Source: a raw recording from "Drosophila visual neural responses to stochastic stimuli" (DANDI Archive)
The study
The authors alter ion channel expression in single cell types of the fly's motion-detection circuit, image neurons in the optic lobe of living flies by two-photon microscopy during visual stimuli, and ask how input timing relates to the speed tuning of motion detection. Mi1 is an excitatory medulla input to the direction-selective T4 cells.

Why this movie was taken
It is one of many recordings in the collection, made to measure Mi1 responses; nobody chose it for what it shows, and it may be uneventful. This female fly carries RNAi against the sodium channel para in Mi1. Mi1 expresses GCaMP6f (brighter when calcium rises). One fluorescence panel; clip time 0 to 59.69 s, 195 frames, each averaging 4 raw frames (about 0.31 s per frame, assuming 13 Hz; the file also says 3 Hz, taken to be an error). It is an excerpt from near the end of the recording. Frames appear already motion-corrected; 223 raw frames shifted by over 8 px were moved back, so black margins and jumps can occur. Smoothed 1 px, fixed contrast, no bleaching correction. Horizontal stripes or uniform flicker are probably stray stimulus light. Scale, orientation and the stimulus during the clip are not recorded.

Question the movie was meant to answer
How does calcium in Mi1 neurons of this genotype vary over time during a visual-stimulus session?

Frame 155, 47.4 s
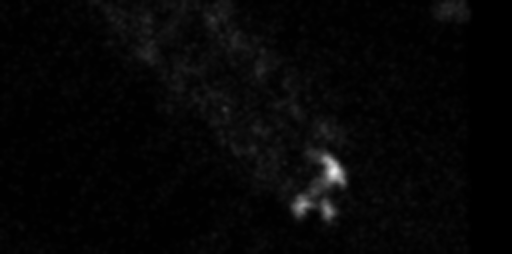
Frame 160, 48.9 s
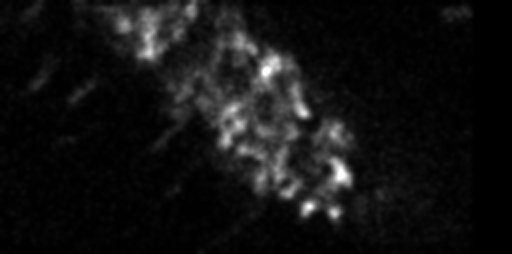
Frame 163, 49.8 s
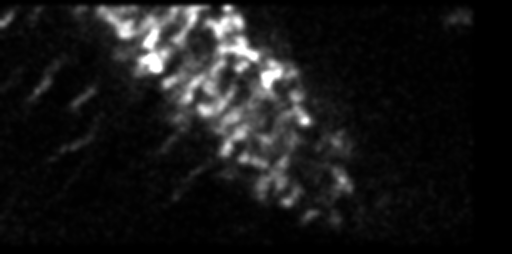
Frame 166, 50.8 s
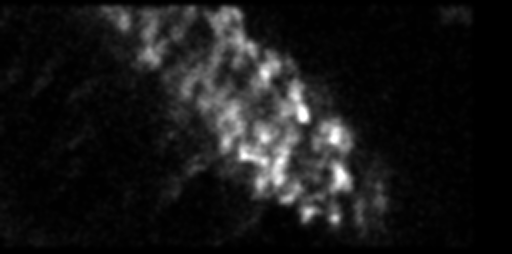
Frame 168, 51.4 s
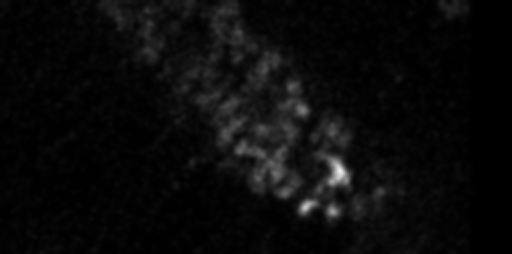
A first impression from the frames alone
Recruitment order runs up the band, then reverses within about a second. Seen: calcium is confined to the lowest arbors at 47.4 to 47.7 s and reaches the upper arbors by 48.9 to 49.8 s while the lowest ones dim. From 50.2 to 51.4 s the upper arbors fall first, the lower ones rebrighten and the lowest persist last. The outside processes follow the same order. Opposite changes in one frame argue against focus or stray light as the main cause. Inference: fixed column latencies cannot give both orders, so a bright feature that reversed direction (or a second feature) probably drove the columns retinotopically. The cells also recover within about a second under para RNAi.

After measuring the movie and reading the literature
Light-sensing columns activate in sequence, both directions
In one fly's visual system, calcium in Mi1 neurons was recruited up a row of columns and then swept back down about a second later; moving light on the screen is the likely cause, but the stimulus log needed to prove it is missing.

The test that would settle the cause, a stimulus log with receptive-field maps, is not available. What follows is a measured sequence in one fly and an inferred cause.

Mi1 neurons form one column per point of visual space, so a bright object crossing the view should light their arbors in turn. Between 47 and 51 s calcium starts in the lowest arbors and reaches the top about 4.7 frames (1.4 s) later: rise order rho 0.94 in 38 of 38 ROIs, weaker (0.66-0.75) if scaled to the whole event. The lowest columns dim to about a third, then brighten while the upper ones fall. This return is clean: fall order -0.95 in 38 of 38 ROIs, second-rise order -0.96 in the 30 where it was measurable. The upper columns give one long response. The nine outside processes share the fall but not, significantly, the rise.

The display did not make this. Unregistered data agree, and a displacement-only simulation gives no order. A common waveform through the same averaged frames gives almost no lag. Averaging four raw frames blurs timing to 0.31 s, but the return spans about ten raw frames. Excerpting cannot create it, though it limits how many events are seen. Motion correction left shifts up to about 12 px. Out-of-plane tilt was not directly tested.

The reader's inference is partly supported. Fixed latency as sole cause is out: 275 of 277 far ROI pairs fall upward in two other events and downward in this one. Retinotopic visual drive is the best explanation. Separate features seem likelier than one that turned round, because event A starts alike but falls upward and the two passes differ in speed. This is a preference: event A's second rise is not significantly ordered (0.31, p 0.07), rise and fall lags disagree, and two earlier events show no consistent order.

Outside support is one sibling para-RNAi fly of five movies. Its activity runs both ways by eye and repeats after 127 frames in 21 of 24 ROIs, as a programmed stimulus would. The opposite-direction sweeps there are strong by one method and weak by two others. The main clip does not repeat at that lag.

Nothing here tests the sodium channel. The source paper could not be opened. The nearest paper opened, PMC13211874, shows local ON receptive fields in Mi1 with the same indicator, from which sequential activation follows. The observation is real and ordinary: a retinotopy and quality check, not a discovery.

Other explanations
(1) One bright feature that reverses: about 18%, not excluded. For: it predicts one merged response at the top and two at the bottom, as seen. Against: recruitment upward takes 4.7 frames and the return 2.5-3.6; event A starts the same way but then falls upward. That last point is weakened because A's second rise is not significantly ordered.
(2) Expanding or contracting disc: about 5%; cannot be tested without the log. Items 1 and 2, with separate features, make up the 88% for visual drive.
(3) Spontaneous or state-driven wave: about 8%. Not excluded in this clip; the 39 s repeat that argues against it is from 1 sibling fly.
(4) Fixed latency or decay gradient as sole cause: about 1%; the fall order flips in 275 of 277 far pairs.
(5) Focus, in-plane motion or stray light as main cause: about 3%. Opposite-sign changes in one step, the displacement simulation and the nearly unchanged off-tissue background argue against it. Out-of-plane tilt was not directly tested.

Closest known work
Nearest paper opened: PMC13211874 (passages). Same: GCaMP6f in Mi1, ON responses to flashes, localized spatiotemporal receptive fields; it uses moving ON/OFF edges to select T4/T5 ROIs. Differs: no para RNAi, and no sequential column map in the passages read. Left as new: only this example of the sequence in both directions, which such receptive fields predict.
PMC10673857 (passages): Mi1 responses to expanding UV discs; averaged ROIs, a spectral question.
PMC7485980 (passages): serotonin in visual neurons; no matching measurement found.
PMC3088675 (not opened, abstract): visual neurons arranged in parallel retinotopic columns; no activity.
PMC5047565 (not opened, abstract): topographic T4/T5 responses; downstream cells.
PMC9474608 (source): could not be opened.

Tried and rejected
The first band mask left out the lowest columns and was replaced by 38 ROIs. A mean-activity detector missed sweeps visible in rec_15982389. A sliding peak-time detector found them (27 real hits against 0.55 per shuffle; main 24 against 0.05), but its hits are overlapping windows, not separate events. Fixed windows there gave 0.19 and -0.03 for the opposite sweeps; dropping peaks at window edges gave 0.54 (p 0.01) and 0.35 (p 0.1). Event C centre of mass was inconclusive (0.14). Corrected from my first draft: 0.90 and 0.95 in rec_15982610 are one event measured twice, and 'similar crossing times' held only for the falls.

